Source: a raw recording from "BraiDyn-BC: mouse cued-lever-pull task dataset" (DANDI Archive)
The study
25 mice were trained over 15 sessions to pull a lever with the right forelimb after a tone for water, while activity across the dorsal cortex was imaged. The dataset asks how cortex-wide activity relates to movement and to behavioural change during learning; the same mice were also imaged at rest and during sensory stimulation under anaesthesia.

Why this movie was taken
It is an awake resting-state session after the day-15 task, with the mouse satiated: no tones or rewards, lever free to pull. Head-fixed female VG1-GC#130 (VGluT1-Cre::Ai162), GCaMP6s in excitatory neurons, seen through the intact skull; population signal, not single cells. Olfactory bulbs at top, visual cortex at bottom, left hemisphere on the left. Left panel: blue-excited fluorescence, fixed contrast. Right panel: blue minus violet dF/F against each pixel's 25th percentile in this clip, -5.9% (black) to +35.9% (white); some blood-flow signal may remain on vessels. Nine raw frames averaged per frame, about 0.3 s apart, 0-59.4 s; an excerpt of a longer recording. No spatial scale. Lever pulls: 2.6-2.9, 7.1-8.6 (intermittent), 12.2, 18.4-18.6, 29.4-35.1 (intermittent), 56.2-59.0 s (intermittent). Body movement exceeds twice the session average in the 2 s bins from 30-34 and 56-60 s; no licks.

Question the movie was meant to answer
How does activity across the dorsal cortex vary over time and place at rest, and does it relate to spontaneous lever pulls and body movement?

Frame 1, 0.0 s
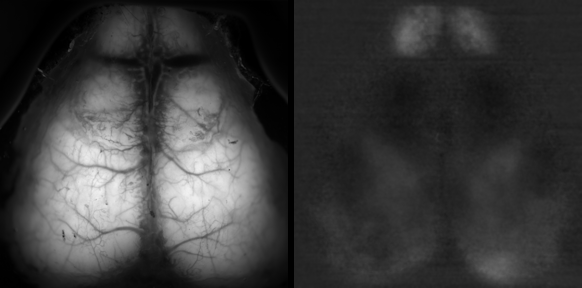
The excitatory neurons of the dorsal cortex are seen here through intact skull, with the olfactory bulbs in front, then frontal and motor cortex, the somatosensory fields and, at the back, visual cortex. VGluT1-Cre restricts GCaMP6s to glutamatergic cells, so when they fire and calcium enters, the pooled fluorescence of their dendrites, axons and somata rises; the sensor's slow decay smears activity over roughly a second. Callosal links and shared thalamic and neuromodulatory input usually make the two hemispheres rise and fall together. With the mouse sated and no tones or rewards, the recording asks how this activity varies spontaneously, and whether it follows lever pulls and body movement.

At this moment, with no pull under way, the cortex is mostly quiet. Frontal cortex sits at or slightly below its baseline on both sides, while a faint, roughly symmetrical band runs through the medial somatosensory and parietal region. Posterior visual cortex is more active in the right hemisphere than the left, so symmetry is incomplete. The olfactory bulbs are the most active region: both are raised in a mottled pattern, probably reflecting mitral and tufted cells driven by sniffing or odour, although breathing is not measured and residual blood-flow signal could contribute.

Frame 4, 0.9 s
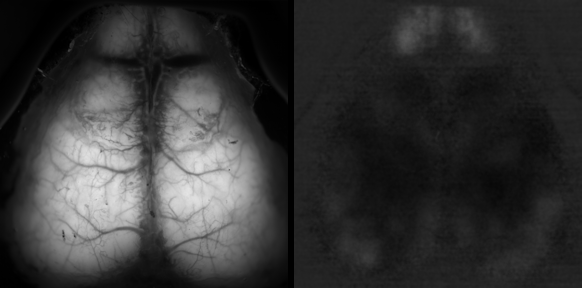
The cortex sinks into a quieter, down-going phase within a second, in sequence rather than all at once. The medial somatosensory and parietal band fades first, by 0.3 s, while visual cortex is still active and its signal broadens on both sides, more strongly in the right hemisphere. By 0.6 s central cortex is already at its lowest, about 3-4% below baseline, and the visual areas have largely fallen too. By 0.9 s only weak activity remains: a patch in left posterolateral visual cortex, a strip along the right posterolateral margin, and faint signal beside the posterior midline, probably retrosplenial.

Because GCaMP6s decays slowly, firing probably dropped before the fluorescence did. No pull occurs here, so this is spontaneous fluctuation, perhaps a shared thalamocortical or neuromodulatory drive waning; visual input or unrecorded small movements could also contribute. The olfactory bulbs dim more modestly, mostly by 0.9 s, and stay the most active region, so they do not simply follow the cortex.

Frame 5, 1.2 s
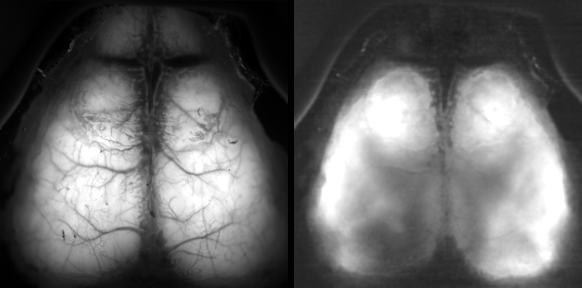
Excitatory neurons across nearly the whole dorsal cortex fire together in one abrupt burst, ending the quiet phase within about 0.3 s. Frontal-motor cortex and the lateral margins of both hemispheres, probably lateral somatosensory and neighbouring auditory fields, approach or reach the top of the dF/F scale. Medial parietal and retrosplenial cortex rise less. Right visual cortex is recruited more strongly than left, repeating the earlier asymmetry. The spread is too fast to show where it began.

Such bilateral recruitment probably needs recurrent excitation, callosal links and shared subcortical drive. It could be a down-to-up transition or arousal, but its size and speed also suggest an interictal-like event, as reported in some other GCaMP6 transgenic lines; one burst without electrical recording cannot settle this. The next pull is 1.4 s away, so no direct motor link is shown. The olfactory bulbs fall as the cortex surges, arguing against a uniform illumination change, although scattered light probably brightens the outer rim.

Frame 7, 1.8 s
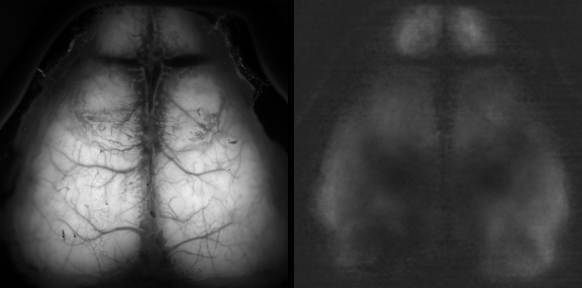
The excitatory neurons stop their shared burst almost as abruptly as they began it. Cortical fluorescence drops by roughly half by 1.5 s and is near baseline by 1.8 s, so firing must have stopped very soon after the peak; in this cortex the sensor's smear also looks shorter than the second or so I gave earlier. The signal fades in place, without a travelling wave: frontal-motor cortex, the lateral margins and right visual cortex, the most strongly recruited regions, keep a weak remnant, while central somatosensory-parietal cortex is already at or slightly below baseline.

Feedback inhibition and potassium-driven hyperpolarisation probably ended the discharge. Its brevity fits an interictal-like event better than sustained arousal, but does not prove it. No pull occurs until 2.6 s.

The olfactory bulbs recover as the cortex falls, starting by 1.5 s and clear by 1.8 s. Cortical feedback exciting inhibitory granule cells could have briefly suppressed mitral and tufted cells, though an independent sniff-linked fluctuation is equally possible. The outer rim dims with the cortex, supporting scattered light.

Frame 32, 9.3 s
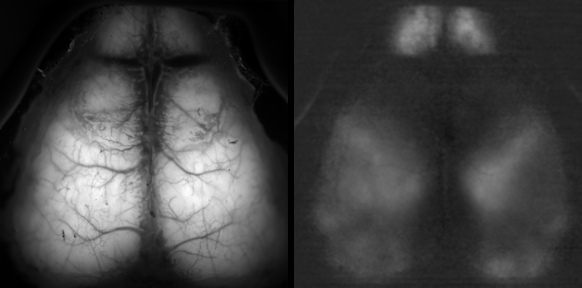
Excitatory neurons discharge together twice more, with distinct bilateral patterns in between. After an undershoot deepest in frontal cortex, medial motor, retrosplenial and parietal-somatosensory cortex rise on both sides of the midline with the first pull, peaking at 3.3 s while lateral frontal cortex stays low. At 4.8 s frontal-motor and lateral cortex burst to about 20% dF/F but spare posterior visual cortex, which becomes active only at 5.4 s, left more than right, so the earlier right bias is not fixed. A broader burst at 6.0 s adds modest visual activity and is followed by low frontal and lateral signal at 6.9 s. Neither burst accompanies a pull, although the second precedes one by 1.1 s, so preparation or arousal competes with an interictal-like event.

As pulling resumes at 7.1 s, an oblique somatosensory band, probably trunk and limb to face areas, rises from below baseline to about 17% by 8.4 s and persists at 9.3 s, after pulling ends. Sensory feedback from limb and posture probably contributes. Yet the band is stronger on the right, opposite to what right-forelimb feedback alone predicts, and it was weaker after the first pull, so its strength varies with more than lever contact.

The bulbs stay bright through the 4.8 s burst but dip with the 6.0 s one, so bursts do not consistently suppress them.

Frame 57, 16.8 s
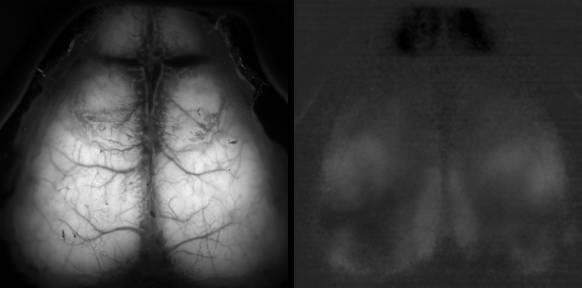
Excitatory neurons discharge together again at 10.5 s, but this burst is regional: frontal-motor and lateral somatosensory cortex rise strongly on both sides while visual cortex stays near baseline, as its posterior part did at 4.8 s. That sparing argues for shared frontal-somatosensory recruitment rather than a light artefact. By 11.7 s nearly the whole cortex is below baseline, deepest laterally, as expected from inhibition and hyperpolarisation after intense firing; incompletely corrected blood inflow could deepen it. An interictal-like event is plausible, though preparation or arousal could also act 1.7 s before the next pull.

With that 12.2 s pull, medial somatosensory cortex rises weakly on both sides by 12.3 s, out of the undershoot and with little body movement, so even a brief pull engages this territory. Visual cortex then sinks to about -5% by 12.9 s and bursts alone at 14.1 s: its posterolateral margins reach about 20% within 0.3 s in both hemispheres while frontal and medial somatosensory cortex change little. A smaller repeat, stronger on the left, comes at 16.2 s, before lateral somatosensory and retrosplenial cortex dominate at 16.8 s. Local recurrent excitation or visual input could drive these posterior events; no pull does.

The bulbs had already fallen to baseline by 10.2 s, so the first burst did not cause that fall, and they are mostly below baseline from 13.5 s.

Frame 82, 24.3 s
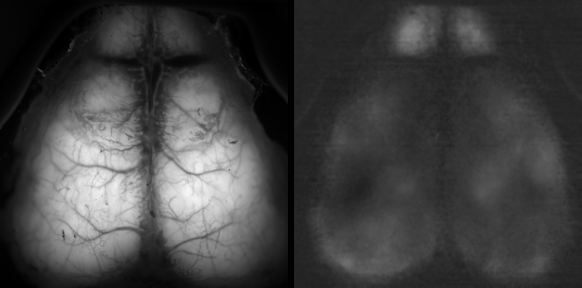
Excitatory neurons become broadly active from lateral somatosensory cortex, 1.3 s before the 18.4 s pull. Lateral fields jump to about 15% on both sides at 17.1 s, then visual, frontal and medial cortex join by 17.4 s, so pull feedback cannot start this; preparation or arousal probably contributes. As the pull occurs, medial somatosensory cortex, the probable trunk and limb fields, roughly doubles to 20% by 18.6 s, more on the right, repeating the 8.4 s pattern. This second rise fits added sensory feedback, and its bilaterality suggests postural involvement, although body movement stays below the session average. By 19.2 s activity lies in lateral frontal and somatosensory cortex while retrosplenial and most visual cortex fall.

By 20.1 s visual cortex is well below baseline except for a small right patch, already faint at 19.2 s, perhaps retinotopically local input or spontaneous activity. After a weak diffuse rise at 20.7 s and a trough near 22.5 s, frontal and lateral cortex recover by 23.1 s. Left visual cortex joins first, and both hemispheres are broadly active by 23.7 s before breaking into patches at 24.3 s, all without a pull.

The bulbs peak with the cortex at 18.6-18.9 s, further weakening the suppression idea, then swing below baseline by 19.8 s. In head-fixed awake mice sniffing averages about 3 Hz [PMC3610170], too fast for these frames to resolve, so these slower swings could at most reflect changing sniff vigour.

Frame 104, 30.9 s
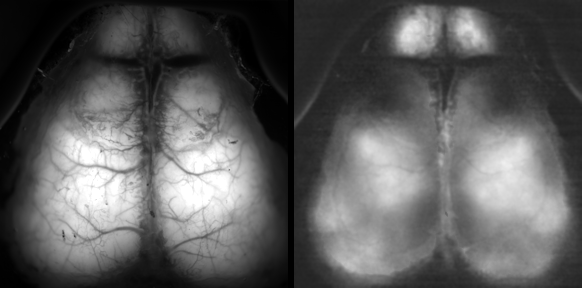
Excitatory activity moves from frontal cortex to the somatosensory fields as the mouse begins its longest pulling bout. A broad rise at 26.1 s, strongest in left lateral somatosensory cortex, gives way to lopsided patches in right visual and left somatosensory-parietal cortex by 27.0-27.6 s. At 28.8 s frontal-motor and lateral cortex jump to about 20% on both sides within 0.3 s, 0.6 s before the pull. This resembles the 10.5 s burst; preparation or arousal could drive it, although an interictal-like event remains possible.

The frontal signal then falls over about 0.9 s as probable limb and trunk fields climb, reaching 15% at 29.4 s, when pulling starts, and 28% at 30.9 s in both hemispheres, with visual cortex raised and lateral frontal cortex back near baseline. Body movement is high from 30 s, so whole-body sensory feedback plus arousal fits better than right-forelimb feedback alone. The sharp line along the midline itself is probably residual blood-flow signal from the sagittal sinus, since it does not follow the flanking cortex; the activity at 3.0-3.3 s was different, paired medial cortex beside a darker sinus.

The bulbs, below baseline at 27.3 s, recover to about 9% by 28.5 s, drop by 6% with the frontal burst and then surge to 23% by 30.9 s. That drop is compatible with brief cortical suppression, whereas the surge favours sniffing or arousal.

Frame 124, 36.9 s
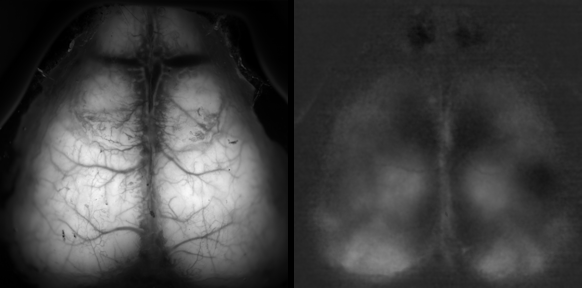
Excitatory neurons sustain the somatosensory pattern for the high-movement period, then release it gradually. Probable limb and trunk fields stay strongly active on both sides through 33.0 s while lateral frontal cortex remains low; visual cortex peaks near 31.8 s, more on the left. This plateau of over 2 s is unlike the brief 1.2 s burst and fits continuing sensory feedback plus arousal. The fields weaken by 33.9 s and further by 34.8 s, although intermittent pulling lasts until 35.1 s, so their activity follows body movement better than the lever.

The bulbs stay high at 34.8 s, then fall to baseline by 36.0 s and below it by 36.9 s; perhaps active sniffing ended with the bout. At 36.0 s frontolateral cortex rises modestly, a partial reversal of the movement pattern, but fades by 36.9 s. Visual cortex and a medial parietal or trunk patch then remain active on both sides, while medial motor cortex and a right lateral patch, possibly barrel or auditory cortex, dip below baseline.

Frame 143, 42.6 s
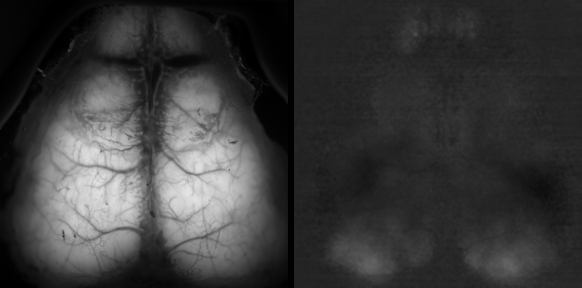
Excitatory neurons keep cycling through bilateral patterns after the long bout, with no pull and no body movement above twice the session average. The medial parietal or trunk patches outlast the bout, persisting through 38.7 s and fading by 39.6 s, when lateral somatosensory cortex falls below baseline, more deeply on the left. A diffuse rise at 40.8 s then spares most of visual cortex. By 41.7 s the somatosensory fields and medial motor cortex are active while lateral frontal cortex stays low, a weaker version of the 30.9 s movement pattern. The bulbs surge with it, so sniffing, whisking or small postural movements with arousal could drive both; this map does not require a pull.

By 42.6 s that activity has collapsed, leaving visual cortex active on both sides.

The midline strip persists through 40.8 s while neighbouring cortex rises and falls, then disappears as that cortex becomes active at 41.7 s, strengthening the case for sinus blood flow over neuronal firing.

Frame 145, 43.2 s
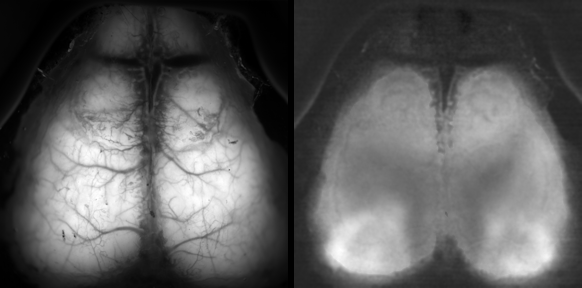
Excitatory neurons across almost the whole dorsal cortex burst together again, this time in two visible steps. By 42.9 s frontal, lateral and visual cortex have all risen on both sides, to about 9-13%. The largest rise is in a right lateral field, possibly barrel or auditory, close to tissue that was below baseline 0.3 s earlier, so release from inhibition could help. By 43.2 s the second step is greatest in visual cortex, already weakly active beforehand, which reaches about 30% posterolaterally; the slightly dimmer interior hints that higher visual areas outpace part of primary visual cortex. Frontal and visual areas start in the same frame, so no frontal-to-visual spread is resolved.

The oblique somatosensory band that was active during movement is recruited least. With no pull and no body movement above twice the session average, sensory feedback from the bout is an unlikely driver. Recurrent cortical excitation with shared subcortical input is plausible; an interictal-like event remains possible, though the burst is still growing.

The bulbs are slightly below baseline at 42.9 s, but they had been falling since 42.0 s. Most of this decline therefore precedes the burst and cannot be caused by it.

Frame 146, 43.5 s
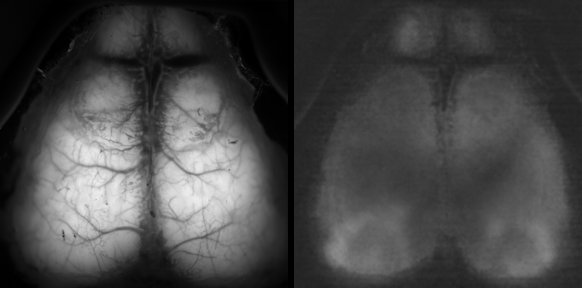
Excitatory neurons end the burst as abruptly as they did after 1.2 s. Within 0.3 s the signal falls by well over half in visual and frontal cortex, so synchronous firing must have stopped at or just after 43.2 s. Activity fades in place on both sides, with no wave carrying it onward. Feedback inhibition and potassium-driven hyperpolarisation are probably again responsible. The whole event spans only about 0.6 s, without a pull, which again fits an interictal-like discharge better than lasting arousal, though calcium imaging alone cannot prove it.

The remnant keeps the burst's map: the visual surround and posterolateral margin, stronger on the left, stay raised around a dimmer core. This ring supports stronger recruitment of higher visual areas than of part of primary visual cortex. The oblique somatosensory band, recruited least, is already close to baseline.

The bulbs rebound as the cortex falls, left more than right, repeating the 1.8 s sequence. Transient cortical feedback onto granule cells is therefore plausible during bursts, although sniffing could contribute.

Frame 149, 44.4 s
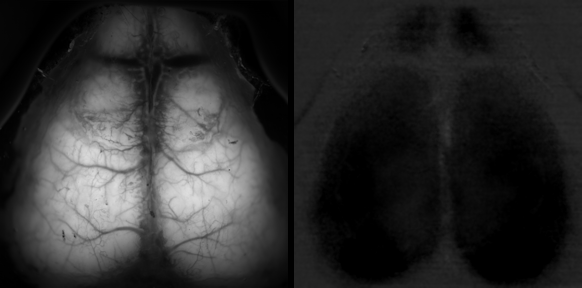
The excitatory neurons pass from the burst into a deep, near-global quiet phase, as they did by 11.7 s. At 43.8 s a weak remnant still rings the visual core; by 44.4 s almost the whole cortex is below baseline, reaching the bottom of the scale in lateral and visual cortex, while medial parietal cortex falls less. The raw fluorescence also dims. Feedback inhibition, hyperpolarisation and lost recurrent excitation probably silence firing, although undercorrected blood inflow could deepen the dip.

The undershoot does not simply track burst strength: the dimmer visual core falls below baseline before its brighter surround. Its dimness at 43.2-43.5 s could therefore reflect earlier or stronger inhibition in primary visual cortex, not only weaker recruitment as I suggested.

The bulbs peak at 43.8 s, then fall well below baseline by 44.4 s, more on the right. With cortex already quiet, burst-driven suppression is an unlikely cause; a sniff-linked swing or shared loss of arousal fits better.

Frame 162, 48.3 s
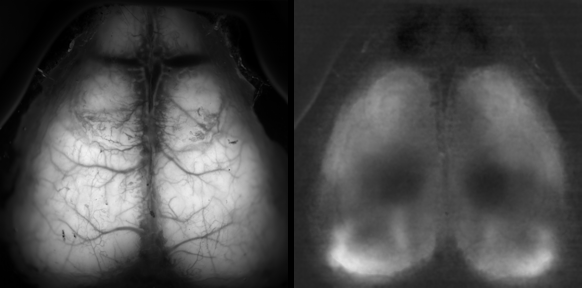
The excitatory neurons climb out of the quiet phase region by region, then discharge together again. Most of the cortex is back near baseline by 45.0-45.6 s with faint somatosensory patches, and a right lateral patch, possibly barrel or auditory, stands out at 46.2-46.5 s. Visual cortex stays low longest. Retrosplenial cortex rises on both sides at 47.1 s, then a frontal-to-lateral arc joins it at 47.7 s. Visual margins follow at 48.0 s, and by 48.3 s visual cortex has swung from below baseline to the strongest activity, left more than right.

Frontal-lateral cortex thus leads visual cortex by about 0.3 s here, unlike at 42.9 s, when both rose in the same frame, so this may reflect which region recovered first from refractoriness rather than a fixed route. There is still no pull or high body movement. Medial parietal-somatosensory cortex is again spared. The posterolateral visual margin, at 22-26%, outshines a core of about 13-14%, with a narrow medial strip also raised, so this map is reproducible, though weak recruitment and early inhibition remain possible explanations.

The bulbs swing between about -4% and +4% from 45.0 s onward without a burst, and their dip at 48.3 s is no larger than the one at 47.1 s, so it need not be caused by the cortical discharge.

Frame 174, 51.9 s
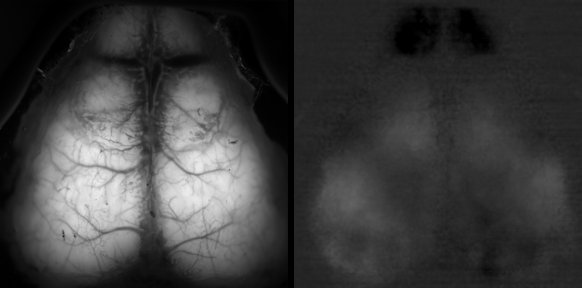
Excitatory neurons end this burst region by region and then fire a second wave about 1.5 s later. By 48.9 s visual cortex has fallen below baseline, deepest in its core, supporting strong inhibition there. Meanwhile the frontal-to-lateral arc strengthens on both sides and persists at 49.5 s, though weaker on the right. Such prolonged activity fits a brief interictal-like discharge less well, and shows that frontal-lateral firing does not simply hand over to visual cortex.

From 49.5 s activity spreads into medial motor and retrosplenial cortex, and visual cortex rebounds from about -5% to +5% by 49.8 s, making the whole cortex as active as at 48.3 s, with lateral fields strongest at 15-18%. These lateral fields, possibly barrel or auditory, and medial motor cortex stay active at 50.1 s while the bulbs rise. Rodents often whisk and sniff together, so that could link the two, though neither was measured; no pull or high body movement occurs. By 50.7 s mainly left lateral and right visual patches stand out. By 51.3 s most of the cortex is quiet, deepest along the recently active lateral margins, consistent with inhibition or hyperpolarisation. Medial motor and lateral cortex recover weakly by 51.9 s, while the bulbs stay far below baseline, again uncoupled from a burst.

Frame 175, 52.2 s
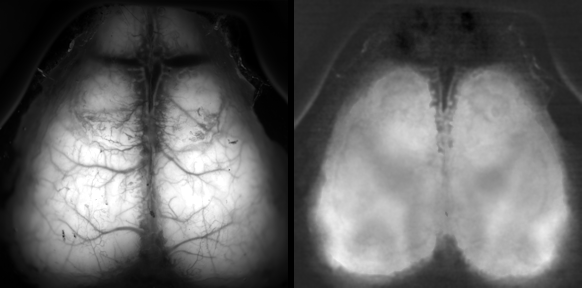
Excitatory neurons across both hemispheres burst together within 0.3 s, from a cortex that was only weakly active in medial motor and lateral fields. This is one of the broadest discharges so far: frontal, motor, lateral and visual cortex all rise strongly, and retrosplenial and somatosensory cortex join them at about 20%. No frontal-to-visual order is visible, so the frontal-lateral lead at 48.3 s is not obligatory, or was crossed too fast to resolve. Shared subcortical drive with recurrent and callosal excitation is likely; an interictal-like event remains plausible, with the next pull 4 s away.

The posterolateral visual surround is strongest on both sides, again enclosing a dimmer core, though here by only a few per cent. Paired parietal-trunk patches are local low points, but they are recruited about as strongly as lateral frontal cortex. The left medial motor field, already weakly raised, is another peak, perhaps because it was closer to threshold.

The bulbs were far below baseline beforehand and are now less so, though scattered cortical light may contribute; burst-linked suppression is therefore not consistent.

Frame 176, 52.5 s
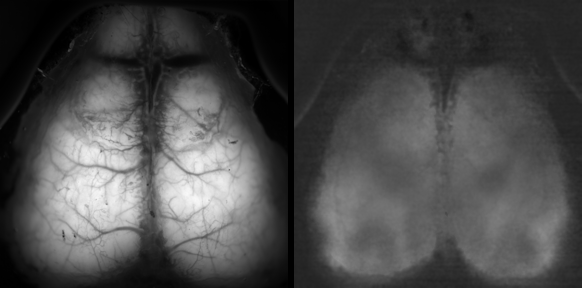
The excitatory neurons stop their shared discharge within about 0.3 s, as they did after the 1.2 and 43.2 s bursts and unlike the drawn-out ending after 48.3 s. Calcium signal drops by well over half in most of both hemispheres and fades in place, so no wave carries the activity onward. The whole event lasts only about 0.6 s, with no pull for another 3.7 s, which keeps an interictal-like discharge plausible; feedback inhibition and hyperpolarisation probably end it.

The remnant keeps the burst's map: left medial motor cortex and the visual surround stay highest. The visual core loses about 57% of its signal against 52-55% in its surround, too small a difference to show stronger or earlier inhibition there. Lateral frontal cortex loses more, nearly two thirds, so termination is fastest in front. Cortex is still mostly above baseline, so no undershoot has appeared yet.

The bulbs keep recovering, left more than right, while cortical light falls. Scattered light therefore cannot explain this part of their rise. It began before the burst ended, so it is not simply release from suppression; an independent swing in bulb drive is likelier.

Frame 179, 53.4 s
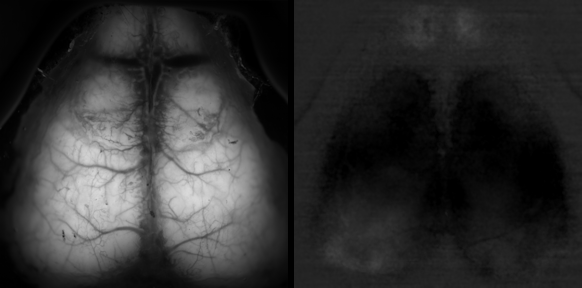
The excitatory neurons pass into the undershoot that was still missing at 52.5 s, and it spreads unevenly. Frontolateral cortex falls below baseline first, by 52.8 s, while medial motor cortex and the visual surround keep a weak remnant. By 53.4 s frontal-motor, retrosplenial and lateral cortex are deeply suppressed, most on the right, and raw fluorescence has dimmed. Inhibition, hyperpolarisation and lost recurrent drive probably explain this, although undercorrected blood inflow could deepen it.

Left visual cortex escapes, staying slightly above baseline, while the right is nearer baseline; after the 43.2 s burst both sank. The left visual core, dark at 52.8 s, rises to match its fading surround by 53.1 s, so its inhibition may be brief and followed by renewed firing, perhaps from local or visual input, rather than always deep and lasting as 44.4 s suggested.

The bulbs peak at 53.1 s, then decline as the cortex sinks further. They had been climbing since before the 52.2 s burst, so this peak is not a rebound from burst-linked suppression; a slow change in sniffing or arousal fits better.

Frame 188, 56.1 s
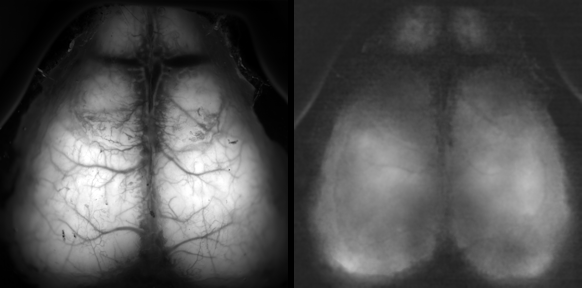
The excitatory neurons leave the undershoot in two stages, a weak frontolateral recovery and then a broad activation just before the pulling bout. Frontolateral cortex rises modestly on both sides by 54.3 s and fades by 55.2 s, while visual cortex stays suppressed. Left visual cortex also sinks by 54.0 s, so its escape noted at 53.4 s was only a delay.

Lateral and retrosplenial cortex begin to rise at 55.5 s and both hemispheres surge by 55.8 s. By 56.1 s probable limb and trunk fields and a right lateral field are strongest, with the posterolateral visual margin also high and frontal cortex weaker. Most spontaneous bursts recruited this somatosensory territory less than its neighbours and frontal cortex strongly, so this resembles the 30.9 s movement pattern more than a burst. It begins at least 0.4 s before the 56.2 s pull, so lever feedback cannot start it. Average body movement from 54 to 56 s is also low, so preparation or arousal, or a small unresolved postural adjustment, probably starts it. In other mice, cortex-wide activity, most informatively in limb somatosensory cortex, predicts self-initiated lever pulls seconds ahead [PMC9671502].

The bulbs plunge by 55.2 s without a cortical burst, then rise with the cortex, favouring sniffing or arousal over cortical suppression here.

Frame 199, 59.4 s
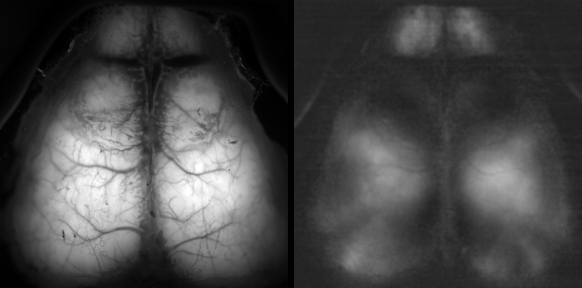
The excitatory neurons turn the broad pre-pull activation into a sustained somatosensory pattern, repeating the long bout's map. By 56.7 s activity concentrates in probable limb and trunk fields on both sides, while lateral frontal cortex sinks to baseline, lowest around 57.6-57.9 s. The fields stay strong, above 19%, through 58.8 s, unlike the sub-second bursts, so continuing feedback from a moving body plus arousal probably maintains them. At 59.4 s, after the last pull, they remain active, more on the right. Right-forelimb feedback should favour the left, so posture and other limbs probably contribute; ongoing movement or slow sensor decay could explain the persistence.

Visual activity shrinks to patches, left more than right, and retrosplenial cortex returns to near baseline. The bulbs surge by 56.7 s and only start declining by 59.4 s, consistent with movement-linked sniffing. The midline strip reappears at 56.7 s and fades while the fields persist, again favouring residual sinus blood-flow signal.

Across this clip, vigorous movement brings a reproducible somatosensory state: the signal of these fields tracks body movement across the 2 s bins (r about 0.93), whereas lateral frontal cortex does not (r about -0.1), and the global bursts need no pull.

